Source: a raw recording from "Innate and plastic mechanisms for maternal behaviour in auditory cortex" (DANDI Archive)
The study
The authors image calcium in excitatory or inhibitory neurons of the auditory cortex of female mice while playing tones, recorded pup distress calls or tempo-morphed calls. They ask how much of the cortex's sensitivity to pup calls is innate, and how experience with pups and oxytocin shape it.

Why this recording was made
It is one of a series. Initially naive virgin females were co-housed with a mother and litter, tested for pup retrieval every 12 h, and imaged at baseline, at first retrieval and 24 h later. This one is from the first-retrieval stage, with prototypical calls played (most common interval between syllables; the session name lists 71b, j6a and 61f). Sound times are not stored. In vivo two-photon imaging; one grey panel shows a calcium indicator (type not recorded) in inhibitory neurons, brighter as calcium rises with firing. The excerpt is raw frames 139-372 of 1220, about 3.9 frames/s, 58.62 s. A 5-frame running mean (1.3 s) blurs fast changes; there is slight spatial smoothing and fixed contrast. Flickering grain is photon noise. Motion and bleaching are uncorrected; scale is unknown; the view may be rotated or mirrored. The clip was not chosen for its content and may be uneventful.

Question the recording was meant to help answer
Do inhibitory neurons in auditory cortex change in brightness during a session of pup calls, and if so which cells and when?

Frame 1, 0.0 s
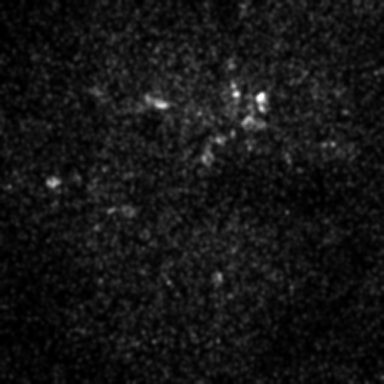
This is auditory cortex in a living mouse (awake or anaesthetised is not stated), where a sparse population of GABA-releasing interneurons carries a calcium indicator. In auditory cortex generally, thalamic and local excitatory input depolarises these cells, spikes open voltage-gated calcium channels, and the indicator brightens within a fraction of a second, then fades as calcium is pumped out. Their GABA sets the gain and timing of neighbouring excitatory cells, so a change in inhibition could alter how pup calls are heard. This female has just begun retrieving pups, and the recording asks which interneurons respond to prototypical calls.

Only a scattering of interneurons stands out now, most in a loose cluster with a few isolated cells, as expected for a minority cell class. Several cells show a dim centre inside a brighter rim, probably a soma whose nucleus excludes the indicator; the elongated bright profile may be a soma with a proximal dendrite. The compact, brightest spots could be active cells, strong expressers or indicator-filled, unhealthy cells. A single frame cannot separate these, so it serves as a reference rather than a measure of firing. The faint background is probably neuropil plus photon noise, and silent interneurons may be hidden in it.

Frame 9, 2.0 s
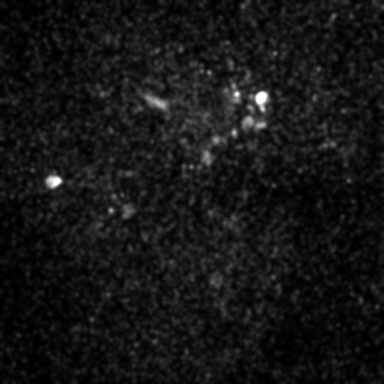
Two interneurons load with calcium over these two seconds while most of their neighbours do not. The isolated compact cell, far from the cluster, more than doubles its signal in about 1.5 s, becoming one of the brightest in the field, and stays high. The brightest cell of the cluster gains about half as much again, more gradually and partly hidden by the display ceiling. The tissue hardly moves sideways, by well under a tenth of a soma's width, and the distant pair and near-edge soma stay roughly level, so neither a field-wide brightness change nor a lateral shift explains the rise; a small focal shift could still contribute.

The likely cause is a burst or sustained rise in spiking that brings in calcium through voltage-gated channels faster than pumps and buffers clear it. The 1.3 s averaging would smear even an abrupt onset into such a ramp. The elongated cell fluctuates without a clear trend. The isolated cell's rise argues against its being an inert, indicator-filled cell, one of the options raised earlier. Without sound times, a pup call and spontaneous or arousal-linked firing remain equally possible triggers.

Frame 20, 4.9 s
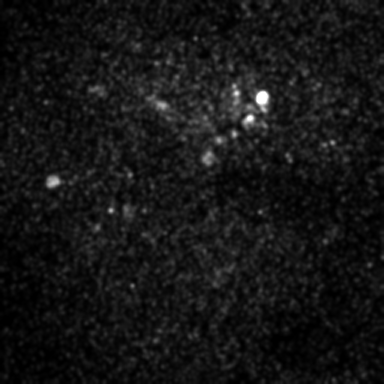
The isolated interneuron is now clearing its calcium, while a different cell in the cluster begins to load. The isolated cell stays near its peak until about 2.6 s, drops mostly by 3.6 s, then levels off at about two-thirds of it. This completes a rise and partial fall, as expected when firing slows and pumps and exchangers outpace calcium entry; the remaining signal could be baseline indicator or continued low-rate spiking. It further weakens the inert-cell explanation.

The cluster cell just below the brightest one does the opposite: it is dim through about 3.8 s, then brightens by 4.4 s and more by 4.9 s, probably from new spiking. The brightest cell is at the display ceiling, so its calcium could vary unseen. The staggered timing suggests these cells are not driven by one shared, synchronous input, though they could prefer different sounds. The elongated cell fades by about a third between 2 and 4 s, but its changing outline and the dimming of a spot next to the newly bright cell leave a small focal shift possible.

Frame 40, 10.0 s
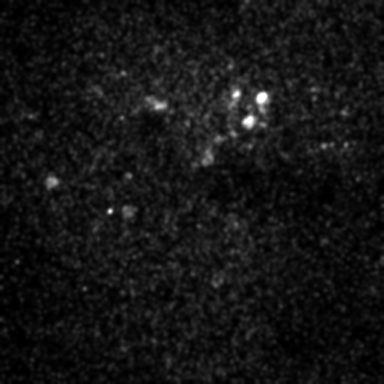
The cluster interneuron that had begun loading goes through two bright episodes here. It stays bright from about 5.1 to 7.7 s, drops to about half by 8.2 s, then is bright again by 9.2 s and remains so at 10.0 s. Two bouts of spiking, separated by a pause long enough for pumps and exchangers to clear calcium, would fit. The cluster's brightest cell, however, follows much the same course: it peaks near 6 s, dips by more than a third at 8.2-8.4 s and recovers by 9.5 s. A shared excitatory input with a common pause could produce this, from repeated calls or spontaneous activity, and so could a brief change of focus within the cluster.

The isolated interneuron differs. It stays fairly bright through the cluster's dip, so the whole field did not lose focus, then fades between 8.4 and 10.0 s just as the cluster pair recovers. It had also swung up near 6 and 7.7 s, perhaps from further spiking, so its clearance is interrupted rather than smooth. The elongated cell becomes more distinct by 6.7 s, ending its earlier fade. The pair in the cluster may therefore share drive or focus, while the isolated cell follows its own.

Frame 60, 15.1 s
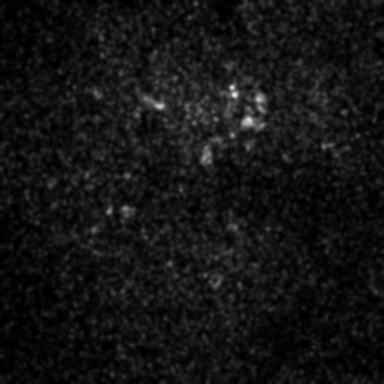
The two brightest cluster interneurons continue to rise and fall together. Both dim at 10.8 s, recover from 11.8 to 13.3 s, then fade, with the upper one losing more than half its signal between 13.6 and 14.8 s while the lower loses only about a third. Shared excitatory drive, perhaps from calls or arousal, followed by calcium clearance could produce this. A focal shift is at least as plausible: both dips come as the tissue drifts the same way, and faint neighbouring profiles sharpen when the bright pair dims. A dim soma below the pair is visible at 10.8, 14.3 and 15.1 s but is largely lost at 12.5 and 13.3 s. These changes therefore say little about drive to individual cluster cells.

Away from the cluster, the round isolated soma fades almost steadily through the whole interval, from about two-fifths of its opening peak to nearly nothing by 15.1 s. Because it does so through the cluster's dip, recovery and second dip, slow calcium clearance as its firing winds down is the simplest reading. A tiny compact profile beside a dim soma drops mostly between 10.8 and 12.5 s; this too could be clearance, although such a small profile is easily carried out of focus.

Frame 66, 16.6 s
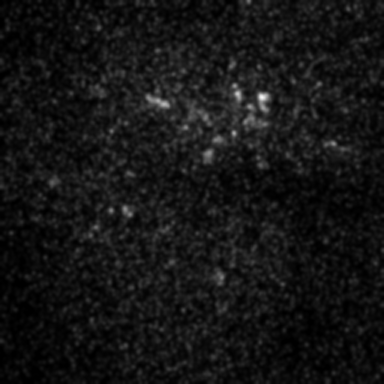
The brain tissue itself probably moves here, so most brightness changes cannot be read as firing. Somata across the field, from the elongated cell and the cluster to the small pair and the lone soma far from them, shift slightly in the same general direction, mostly after about 15.6 s. Thin processes beside the cluster, probably dendrites or axons, become clearer by 16.6 s, and the two-spot profile changes into a spot with a short stalk. A new focal plane cutting through different parts of the same cells explains this better than calcium does. Posture, locomotion or breathing could be the cause, but the animal is not seen.

Within the cluster, the lower bright interneuron fades from about 15.6 s while the upper one brightens through 16.6 s. Calcium clearing in one and entering the other would look the same, so these opposite changes are weak evidence for cell-specific firing. The elongated cell's clearer outline is likewise ambiguous.

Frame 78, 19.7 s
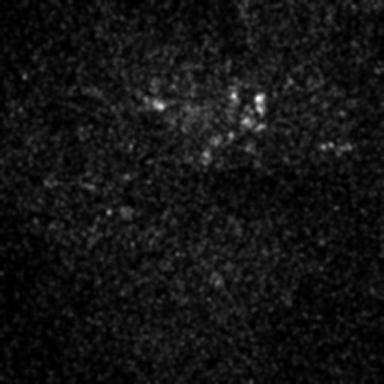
Two neighbouring interneurons in the cluster may go through a brief shared calcium episode here, but the tissue is still drifting. The cluster's brightest cell and the smaller bright profile beside it strengthen from about 17.7 s, peak around 18.2-18.7 s and weaken by 19.7 s. A short bout of common excitatory drive followed by calcium clearance would fit. The tiny compact cell of the distant pair is instead faint near 18.2 s and recovers by 19.2 s, so brightness did not rise everywhere, though a tilting focal plane could produce the same opposition.

Motion evidence continues: the cluster, distant pair and lone soma all creep slightly the same way, more slowly than a sudden jerk would produce. The elongated cell loses its far end while the end nearer the cluster stays bright, and the thin processes beside the cluster fade, as if the plane is leaving parts of them. A spotted process farther out becomes clearer, so it probably enters focus. None of this can be tied to a pup call.

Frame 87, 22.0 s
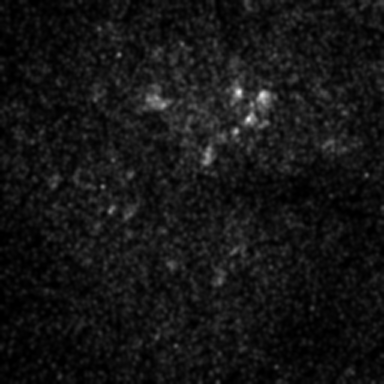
The tissue makes the largest and fastest shift so far, and the focal plane probably now cuts these interneurons at a different depth, so little here can be read as spiking. The cells hold nearly steady until about 20.7 s. From about 21.2 s, and fastest between 21.5 and 22.0 s, the cluster, distant pair and lone soma all travel the same way, by roughly a third of a soma's width before the interval ends, and they are still moving. A postural adjustment or a bout of movement could do this, but the animal is not seen.

The brightest cluster cell opens from two spots into a curved rim at 21.0 s, before the main shift, which fits cytoplasmic indicator around an indicator-poor nucleus; the two spots were probably parts of one soma's rim. By 22.0 s it looks like a broader, filled soma, and the elongated cell gains a broad lobe, but these frames average positions before and after the jump, so both shapes may be blends. The spotted process beyond the cluster blurs for the same reason. The cell below the brightest pair strengthens from 21.5 s; calcium entry could explain it, but refocusing could too. The apparent shared episode at 18.2-18.7 s is therefore weaker evidence for firing.

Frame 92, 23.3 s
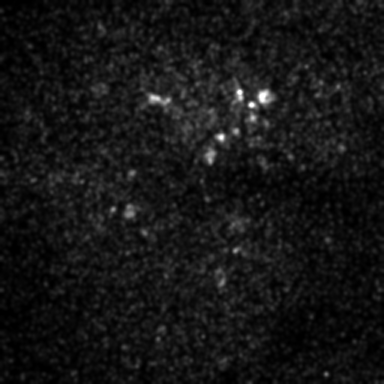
The interneurons finish their shift and settle into a new focal plane here, which reveals their structure more than their spiking. The field completes the last part of its sideways jump by about 22.8 s and then stays still to 23.3 s, while cells far apart change together. The cluster's brightest soma tightens into a thick rim around a darker centre, the lone distant soma becomes a faint ring, and the dim soma of the distant pair gains a clearer outline. The upper cluster cell shows a thin process, probably a dendrite, and the elongated cell narrows as its broad lobe disappears by about 22.5 s. That lobe, and the filled soma at 22.0 s, may have been two tissue positions blended by the running mean rather than a new cell and filled cytoplasm.

Two compact profiles emerge in the cluster: one beside the brightest soma, bright by 22.5-22.8 s, the other next to the near-edge cell, roughly quadrupling between 22.0 and 23.3 s. They could be dendrites cut crosswise or small somata entering focus, though calcium entry may add to their brightness. The cell below the brightest pair fades meanwhile, making its earlier rise weaker evidence of firing.

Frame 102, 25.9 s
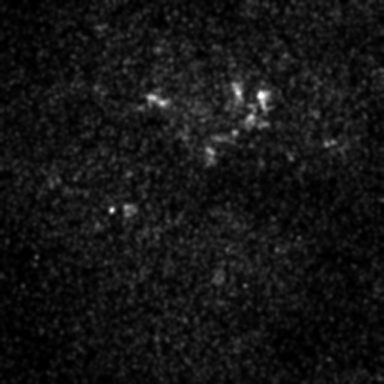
The focal plane probably keeps sliding through these interneurons, exposing their dendrites more than their firing. The near-edge cell's compact neighbour is bright until 23.8 s, fades by 24.6 s, then becomes a thin streak running toward the next spot by 25.1-25.9 s. That favours a neurite first cut crosswise and then lengthwise, over the small soma I had allowed. The upper cluster cell lengthens from 25.1 s, and the brightest soma tapers into a tail by 25.9 s, probably where a dendrite leaves it. The lone distant soma loses its ring after about 24.1 s. The tissue had therefore not settled at 23.3 s, as I suggested.

The tiny compact profile of the distant pair is the best candidate for calcium entry: it climbs steadily from about 24.6 s to 25.9 s while the soma beside it changes little in brightness. Spiking could explain that, but such a small profile could also be a process coming into focus, and no pup call can be matched to it.

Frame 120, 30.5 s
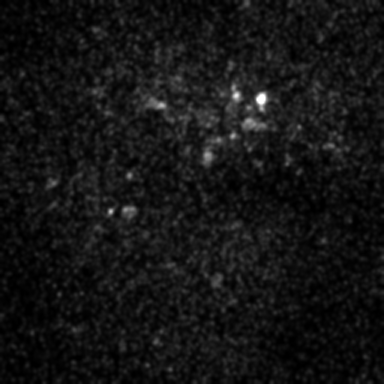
The cluster's brightest interneuron is a good candidate for calcium loading in this interval. Its soma shows a partly hollow rim at 26.6 s, then fills progressively, gaining about a third by 28.7 s while the tissue hardly moves sideways, and peaks near 29.7 s at about 1.6 times its starting signal. Sustained spiking, with calcium entering faster than it is cleared, would produce this slow climb while the elongated cell fades and the soma below changes little. The last part of the climb and the start of a decline by 30.5 s are less secure, because the whole field moves by about a fifth of a soma's width between 28.7 and 30.5 s. Refocusing from a cut through the nucleus to one through dense cytoplasm could add to either, and the ceiling hides the true peak.

Fine processes show that the plane changes. The streak near the cluster's edge rounds into a spot by 27.4 s and then fades, a beaded neurite farther out is sharp only around 26.6-27.4 s, and the near-edge soma shows a rim at 28.9 s.

The distant pair's tiny profile dims by 26.6 s and then fluctuates, so its earlier climb is weaker evidence of calcium entry than I suggested.

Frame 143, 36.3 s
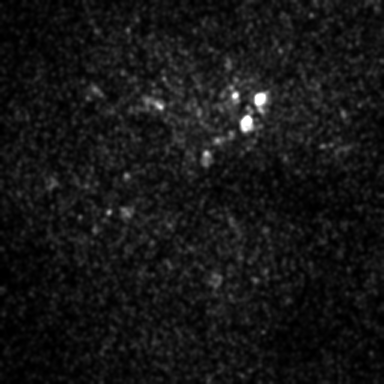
The soma just below the cluster's brightest interneuron, the same cell that had its bouts between 5 and 10 s, fires again and gives the strongest sign of calcium loading since the isolated cell's opening rise. It dims to its low point at 32.3 s, then triples by 33.0-33.5 s. The 1.3 s averaging implies that the true onset was quicker still. The tissue moves sideways by only a few hundredths of a soma's width meanwhile, and the near-edge soma and elongated cell hold roughly level, so a lateral shift cannot explain it. A burst of spikes would. The signal halves by 34.3 s, then climbs through 35.3 s to the display ceiling at 36.3 s, reaching more than four times the low point, as expected if calcium is cleared during a pause and stronger spiking follows.

The brightest cell dims and shows a partial rim by 32.3 s, then rises with its neighbour to 33.5 s, perhaps from shared excitation, but stays bright through the neighbour's dip, so the two do not simply rise and fall together. Depth is not measured, so refocusing is not excluded. It is more of a concern for the 34.3 s dip, because the elongated cell also broadens then, resembling its 30.5 s outline. Pup calls and spontaneous firing remain equally possible triggers.

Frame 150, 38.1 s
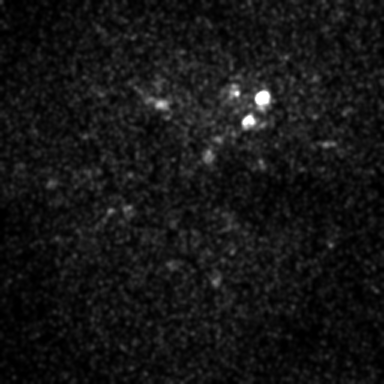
The cell just below the cluster's brightest interneuron may be starting to clear calcium after its surge, but the tissue moves at the same time. This soma stays at the display ceiling until about 37.4 s, then its saturated area shrinks and a notch opens along its lower edge by 38.1 s. Slowing spikes would dim it, whereas the notch fits a new cut nearer an indicator-poor nucleus. The brightest interneuron instead swells into a large, round saturated soma, mostly between 36.6 and 37.4 s, and reaches its highest signal so far at 38.1 s, from calcium entry, refocusing or both.

Refocusing has clear support. From about 36.9 s the cells creep the same way, by a little over a tenth of a soma's width by 38.1 s, the near-edge soma loses its bright cap, the upper cluster cell splits into two spots, and the beaded neurite beyond the cluster sharpens into a short line. The distant pair's tiny profile gains a thin tail, so it is probably a neurite cut crosswise rather than the compact cell I called it earlier.

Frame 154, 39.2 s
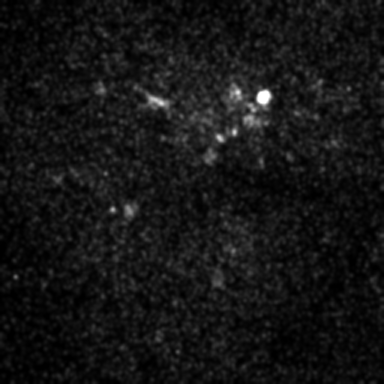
The soma just below the cluster's brightest interneuron loses most of its signal here, but the focal plane is moving through the tissue at the same time, so calcium clearance is only part of the possible explanation. The soma dims steadily from 38.4 s and is a broad, faint, uneven patch by 39.2 s. Slowing spikes would let pumps and exchangers lower calcium on this timescale, and the brightest cell stays saturated throughout, so the drop is local.

Structures elsewhere show refocusing, however. Two compact spots beside the fading soma sharpen, probably neurites cut crosswise, while the elongated cell thins into a streak and the short neurite beyond the cluster fades. The distant pair's tiny profile loses its tail, and its neighbouring soma becomes fuller. This dimming is thus harder to read than the surge that peaked after 36.3 s, which built up while the tissue moved sideways much less; a bright part of the cell may simply have left focus.

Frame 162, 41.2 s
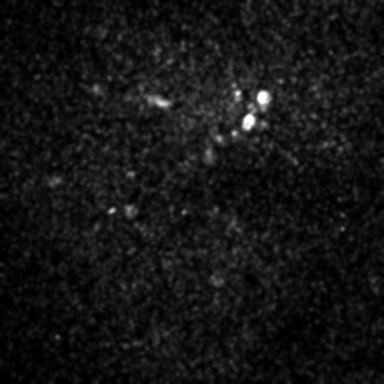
The soma just below the cluster's brightest interneuron probably loads with calcium again, its third rise since 32 s and a repeat of the bouts it showed between 5 and 10 s. It is still a dim patch at 39.4 s, gains a small bright core by 39.9-40.2 s, brightens faster after 40.4 s and reaches the display ceiling by 41.0-41.2 s, more than double its level at 39.4 s. Renewed spiking would fit, and the return of strong signal in this same soma makes recurrent bursting plausible. Whether calls or spontaneous activity drive it remains unknown.

The rise is local: the near-edge soma and the two compact neurites beside it fade, while the brightest interneuron's saturated core shrinks. The tissue moves sideways by less than a tenth of a soma's width until 41.0 s. Refocusing may still contribute, because the brightest interneuron gains a dim lobe below its core, the upper cluster cell tightens into a spot and the elongated cell's thin streak becomes shorter and broader. A plane returning to a brighter part of the soma could therefore supply some of the surge.

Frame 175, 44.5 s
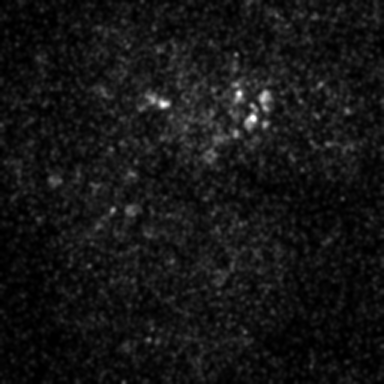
The cluster's two brightest interneurons lose signal together, probably from calcium clearance combined with another slide of the focal plane. Both stay saturated until about 41.7 s, then shrink through 43.0 s. The lower soma partly recovers by 43.5-44.0 s and ends as a small bright core on a dimmer body, while the upper one becomes a dim, elongated profile by 44.5 s. Slowing spikes would allow such a decline over one to three seconds.

Reshaping elsewhere makes refocusing at least as likely for the later part. From 43.0 s the field slides again, the compact neurite near the cluster's edge stretches into a short streak, then fades, and the near-edge soma shows a faint rim. The distant pair's tiny profile dims and, by 44.0 s, extends into a thin line, strengthening its identity as a neurite. The elongated cell's end nearer the cluster brightens from 43.5 s while its far end looks forked, perhaps where dendrites branch. The lower soma's first decline, before 43.0 s, comes with little sideways movement and so fits calcium clearance better than its later changes do.

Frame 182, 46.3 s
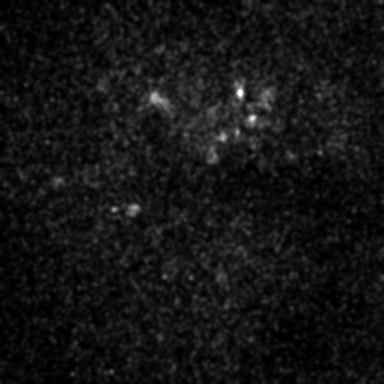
The focal plane probably keeps sliding through the interneurons, changing the elongated cell most. Its signal climbs from 44.5 s to a maximum at 45.3 s, nearly double its level at 43 s, as it broadens into two lobes by 44.8-45.1 s; it then dims and signal concentrates at the far end by 46.3 s, with a thin process trailing toward the cluster. A lobe seen here at 22.0 s could have been a blend of two tissue positions, but the drift is now slow, so the breadth is probably real: an adjacent soma or a wider part of this cell entering focus. Calcium entry could add to the brightness. The distant pair's neurite loses its line.

The cluster's former brightest cell meanwhile breaks into a patchy profile by 45.1 s and a faint, diffuse one by 46.3 s, at about a third of its peak near 38 s. The soma below it loses its dim body and keeps only a compact core. Continued calcium clearance would extend their shared decline, but losing the body and keeping the core fits a cut grazing the soma's edge.

Against these losses, the upper cluster cell touches the display ceiling from about 45.6 s, and the distant pair's soma strengthens mostly after 45.8 s. Both could be loading calcium, but a tilting plane could favour them too.

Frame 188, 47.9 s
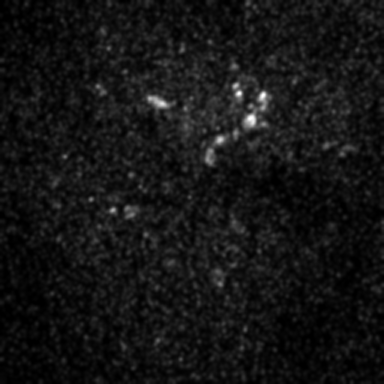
The cluster's two leading interneurons regain signal together, probably because the focal plane returns to brighter parts of them, with calcium entry possible but not separable. The lower soma's core first dims and spreads until about 46.8 s, beside a faint round body, then grows into a large, near-ceiling soma by 47.9 s. The former brightest cell condenses from a diffuse patch into a bright, spotted edge, mostly after 47.1 s. Shared excitation could drive both on this timescale.

Refocusing is visible across the field, however. The elongated cell sharpens into a narrow bar, short processes emerge beyond the cluster, and the distant pair's soma dims and loosens as the cells creep slightly the same way. The near-edge soma and its compact neighbour brighten and nearly join in a curve, supporting the idea that the neighbour is a neurite.

The upper cluster cell splits into two spots bordering a faint ring, perhaps the rim of an indicator-poor nucleus. Its brightening at 46.3 s may therefore have reflected a changing cut rather than calcium loading.

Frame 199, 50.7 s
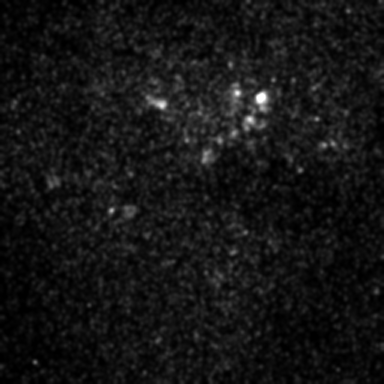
The cluster's two leading interneurons now diverge, weakening the case for the shared drive I considered at 47.9 s. The former brightest cell fills steadily into a round, saturated soma by about 50.2 s, as sustained spiking and calcium entry could produce. The soma below it stays near the ceiling until about 48.4 s, then shrinks to a small bright core by 50.7 s, which would fit slowing spikes and calcium clearance.

Refocusing remains a strong alternative. As the lower soma shrinks, a curved arm appears beside its core from 48.9 s, perhaps part of its cytoplasmic rim or an emerging dendrite. The elongated cell thins into a tapering streak near 49.1 s, then keeps most signal at the end nearer the cluster. The isolated interneuron that dominated the first seconds becomes faintly visible again beyond the distant pair from about 49.7 s, at less than a quarter of its opening peak; weak calcium entry or a small return toward its plane could do this.

A beaded chain runs between the lower soma and the near-edge cell, most continuous near 48.4-49.7 s. The compact neighbour lies along it, further supporting a neurite, though its parent cell is uncertain.

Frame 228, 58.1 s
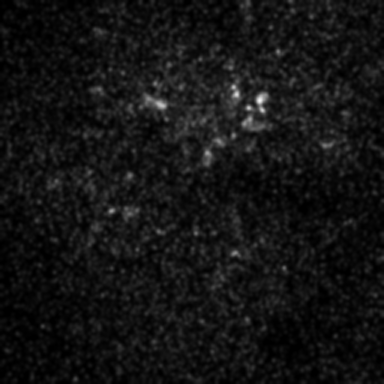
The cluster's former brightest interneuron loses its saturated peak, and calcium clearance may contribute, but refocusing probably dominates. It falls by about a third by 52.5 s, narrows with a downward tail and partly recovers by 53.2-54.3 s, is dim and elongated at 55.5 s, and ends as a moderate soma with a separate spot below. The elongated cell broadens at 55.5 s and sharpens at 56.8 s with little change in total signal, as a changing cut would produce. The lower soma brightens slightly near 53.5 s, then opens into a faint, partly hollow outline from 55.5 s, probably cytoplasm around an indicator-poor nucleus.

The isolated interneuron has a small second episode. It fades by 52.5 s, brightens from 53.8 s to a plateau from about 54.3 to 56.3 s, roughly three times its intervening low and a third of its opening peak, then fades by 57.6 s. Weak spiking or a passing focal change could cause this. At 54.3 s the beaded chain becomes an almost continuous process reaching the near-edge soma, making that interneuron its likely parent, which I called uncertain at 50.7 s.

Brightness in these interneurons does change. The isolated cell's opening rise and the lower soma's near 33 s came while the tissue was almost still sideways, so they are the likeliest calcium events; unmeasured depth keeps them unproven, and none can be tied to pup calls.

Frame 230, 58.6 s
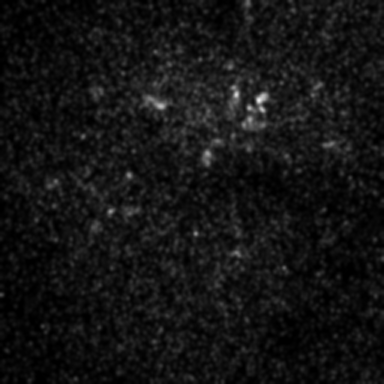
The interneurons hold nearly steady over this last half-second, with no new calcium episode in any cell. The former brightest cell narrows slightly but keeps its bright core and the separate spot below it, while the upper cluster cell, the elongated cell and the distant pair stay close to their previous levels. Because the 1.3 s averaging makes these frames share most of their data, a short burst of spiking could be muted here.

The small changes look more like a shifting cut than firing. The lower soma's hollow outline, still visible at 58.4 s, partly fills by 58.6 s without brightening overall, probably as the plane moves off its indicator-poor nucleus. The beaded process fades while the near-edge soma stays visible, as expected if the neurite leaves focus; its link to that soma remains probable, not proven. The excerpt thus ends without a response that can be tied to pup calls.

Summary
In auditory cortex, inhibitory interneurons release GABA to set how strongly and when excitatory cells answer sounds. Their spikes admit calcium, which brightens the indicator, and pumps then clear it. Here a sparse set of interneurons showed uneven, cell-by-cell changes. The isolated compact cell more than doubled by 1.5 s, fell by 3.6 s, fluctuated until 8.4 s, then faded to near background by 15 s; it reappeared weakly at 54-56.8 s. The cluster's brightest cell peaked near 6, 29.7 and 38.2 s, sank to its lowest at 46.8 s, refilled by 50.2 s, then lost its peak. The soma below it had bouts at about 5-7.7 and 9.2 s, then stronger ones near 33, 36.9 and 41.5 s, a smaller one near 48 s, and was faint by 58.6 s.

The tissue drifted repeatedly, most abruptly at 21-22.8 s, when it moved by nearly half a soma's width, and also near 16, 30, 37-39 and 43-48 s. Somata became rings and spots stretched into processes, as expected when the focal plane cuts cells at different depths. In other work, small depth shifts change somata relatively little but submicron boutons a lot (PMC7318612), so the thin profiles here are the least trustworthy.

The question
Partly. Interneurons do change brightness: chiefly the isolated cell (0-15 s) and the cluster's two leading cells (through most of the clip). Two rises are hard to blame on sideways movement: the isolated cell's at 0-1.5 s and the lower soma's threefold rise at 32.3-33.5 s, when the field was almost still. When the field later returned to its opening position, the isolated cell was about five times dimmer than at its peak. Depth could still contribute. The movie does not show that these changes are responses to pup calls: sound times are missing, motion is uncorrected, the brightest peaks are saturated, and averaging blurs onsets.

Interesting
1. The soma below the brightest interneuron brightens three times within about 10 s (32.3-41.5 s), after two earlier bouts, sometimes with its neighbour and sometimes without. This could be recurrent bursting, perhaps in a different interneuron subtype. Confidence is moderate for calcium entry in the first of the three, low for bursting as a pattern. Motion-corrected imaging with a calcium-insensitive second label, sound times and subtype markers would test it.

2. The whole field shifts in recurrent episodes. These could reflect posture, locomotion or arousal. Arousal and locomotion alter the activity of individual inhibitory neurons in auditory cortex (PMC10216262), so movement might accompany real activity as well as mimic it. Confidence is high for tissue movement, low for its cause. Pupil, face and running records with volumetric imaging would separate the two.

3. A beaded process reaches the near-edge soma at 54.3 s, probably its dendrite, passing close to the lower soma. It could allow local contact or simply pass by. Confidence is moderate for the link and very low for a contact. A depth stack, then synaptic labelling or paired recordings, would test it.

